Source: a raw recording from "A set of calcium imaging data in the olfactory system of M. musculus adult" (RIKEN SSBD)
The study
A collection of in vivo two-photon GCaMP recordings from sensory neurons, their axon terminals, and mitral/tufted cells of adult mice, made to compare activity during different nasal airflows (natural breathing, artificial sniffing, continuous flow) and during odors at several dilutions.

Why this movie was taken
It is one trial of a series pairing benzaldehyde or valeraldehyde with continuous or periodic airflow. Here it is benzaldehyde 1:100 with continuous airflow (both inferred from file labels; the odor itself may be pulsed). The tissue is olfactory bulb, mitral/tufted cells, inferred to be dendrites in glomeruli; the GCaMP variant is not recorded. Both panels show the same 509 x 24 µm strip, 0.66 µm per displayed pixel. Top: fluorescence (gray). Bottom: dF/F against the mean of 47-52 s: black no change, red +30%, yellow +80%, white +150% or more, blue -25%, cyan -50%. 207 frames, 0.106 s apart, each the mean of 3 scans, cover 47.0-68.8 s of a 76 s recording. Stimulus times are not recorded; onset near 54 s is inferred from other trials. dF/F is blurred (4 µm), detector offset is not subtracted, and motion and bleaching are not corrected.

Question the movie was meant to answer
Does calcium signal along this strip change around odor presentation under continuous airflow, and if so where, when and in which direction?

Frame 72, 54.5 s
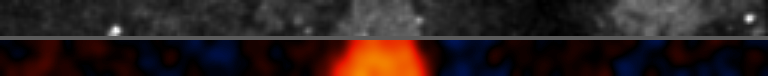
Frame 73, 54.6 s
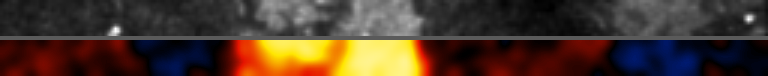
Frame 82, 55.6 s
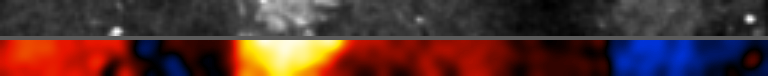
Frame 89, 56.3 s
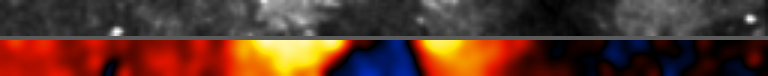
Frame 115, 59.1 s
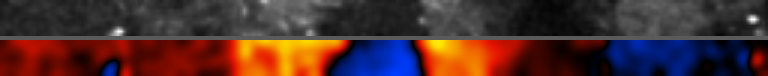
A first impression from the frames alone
Four domains change state together between 55.6 and 56.3 s, as if the early responder had been holding others down. Seen: while the first responder is active, the flank is at or slightly below rest, the brightest glomerulus is clearly suppressed and the late domain is only weakly raised. Between 55.6 and 56.3 s the first responder falls below rest, the late domain climbs to about +60%, the flank reverses to about +20% and the brightest glomerulus returns close to rest. Notes describe these changes separately, without treating them as one transition. Inference: loss of the first responder's output may remove interglomerular inhibition from several neighbours. Independent sensory latencies and adaptation could produce the same order. The second glomerulus stays strongly active throughout, so it is a less likely source of the lifted inhibition.

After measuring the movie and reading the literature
Neighbouring glomeruli shift mostly on their own schedules
When the first-responding patch of a mouse's smell centre fades, two neighbouring patches do become more active, but the brightest patch's apparent recovery is mostly the crest of a 0.6-second rhythm, and it stays held down in all four repeats after the first patch has gone quiet.

First, what is missing: no movie here manipulates G1, shows sensory input, or varies G1's timing independently of odor onset. Causation cannot be tested, and all counts are trials from one field.

The four changes the reader listed between 55.6 and 56.3 s are real and well above noise, and not explained by repeated frames, saturation or drift. They are of two kinds. In both continuous benzaldehyde trials the bright glomerulus, flank and late domain follow a rhythm of about 0.6 s, most simply pulsed odor (inferred). The bright glomerulus rises, sinks back and rises again inside the window. Averaged over a cycle, its +0.25 and +0.28 shrink to +0.08 and +0.10, so its return to rest is mostly a choice of frames. The late domain and flank are different, and this goes against my first reading: the same averaging leaves a genuine joint step in 2 of 2 continuous trials, larger than the change before or after it. G1's main fall comes earlier.

Is G1's silence the cause? For the bright glomerulus the evidence is against: it stays suppressed within pulses when G1 is below rest in 4 of 4 benzaldehyde trials, and rises by +0.20 to +0.27 as odor ends, when G1 changes by 0.02 or less. Late and flank also rise then. In 2 of 2 periodic trials G1 falls but neither flank nor bright shifts appreciably in the window. With valeraldehyde, G1, late and bright are active together in 2 of 2 trials. For the late domain a partial effect remains open: it rises 0.63-0.67 s after G1's half-fall in 4 of 4, but onset-locked odor drive would look the same.

I favour separate, odor-specific dynamics in each glomerulus (about 65%): one fires first and adapts, one facilitates over pulses, one is suppressed during odor, possibly by many glomeruli or by its own sensory input. A G1 contribution to late or flank is about 15%; G1 as sole brake on all three about 5%. Why G1 falls below rest is untested.

The nearest opened paper, PMC8059884, already reports adapting, facilitating and suppressed glomeruli together, with glutamate input mirroring output. PMC6367436 finds strong lateral inhibition from few neighbours, which leaves the partial case possible. The source paper was not found, so whether it plots these traces is unknown.

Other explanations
1. G1 alone holds late, flank and bright down (first reader): about 5%. For: order in 2 of 2 continuous trials. Against: bright suppression outlives G1 in 4 of 4 and eases at odor end; flank and bright do not follow in 2 of 2 periodic trials.
2. G1 adds transient inhibition to late and/or flank on top of their own dynamics: about 15%, raised after a check. For: joint late/flank step, 2 of 2 continuous; late rise 4 of 4. Against: no flank step in periodic, 0 of 2; late falls during frames 75-80 while G1 also falls; late is active together with G1 under valeraldehyde, 2 of 2, though that odor may simply drive it harder.
3. Odor-locked inhibition from many or unseen glomeruli, or direct suppression of sensory neurons: about 50% for bright alone, compatible with the main explanation. For: the release at odor end, 4 of 4. Against G2 as sole source: G2 stays at about 1.5 in 104 after odor end while bright is released.
4. Shared pulse drive or odor build-up steps late and flank together on the third pulse: part of the main explanation, not separable from rival 2 here.
5. Imaging or display artefact: about 3%. Drift is about 1 um; repeats and opposite signs argue against it. G1 spill could feed the first small late bump.

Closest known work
Nearest: PMC8059884 (passages read). Glutamate input to mitral/tufted dendrites adapts, facilitates or is suppressed over successive inhalations; the Fig. 5E caption describes the most sensitive glomerulus adapting more at high concentration while others in the field facilitate. Suppressive calcium responses nearly always accompanied glutamate suppression. Same: early adapting, later facilitating and suppressed glomeruli together. Different: inhalation-driven, several mice, no test of one glomerulus releasing its neighbours. It also allows interglomerular inhibition in a small fraction of glomeruli. Left as new: only the untested possible G1 effect on late/flank.
PMC11908152 (passages read): mitral/tufted glomeruli, benzaldehyde included; excitation and suppression grow together; modelled with interglomerular inhibition, which favours a lateral role. Concentration curves, no within-trial handover.
PMC6367436 (passages read): strong lateral inhibition comes from about 5% of surrounding glomeruli; weak inhibition is commoner. One glomerulus inhibiting a neighbour is thus possible.
PMC4672005 (passages read): spiking changes over sniffs resemble lower concentration.
PMC8127944 (passages read): mitral/tufted glomeruli follow fluctuating odor.
PMC4585128 (not opened; search opening only): habituation and reduced peripheral input.

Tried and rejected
Averaging and excerpting: choosing frames 82 and 89 inflates bright's rise about threefold (+0.25 raw, +0.08 cycle-averaged) but does not create the late/flank step. Each frame averages 3 scans (9.4 frames/s), so a 0.6-s rhythm is well sampled; a fast heartbeat could alias in principle, but the rhythm appears with odor in continuous trials and matches the 0.6-s period of the periodic trials. The 0.6-s boxcar blurs change times by about 0.3 s. The stored dF/F blur (4 um) was not used.
Trial covariance: four trials, 0.09 s range, shared jitter, unusable. Detrended bright with G1 in continuous trials: at most -0.34 and -0.43 near zero lag, +0.55 at lag -3 in 105; bright with flank and late 0.85-0.92. In periodic trials bright with flank 0.94, bright with late lagged, bright with G1 up to -0.61. Valeraldehyde offset: late, flank and bright fall with G1, but odor ends too, so confounded.
My first version called the whole event an artefact of two stills; a check narrowed that to bright.

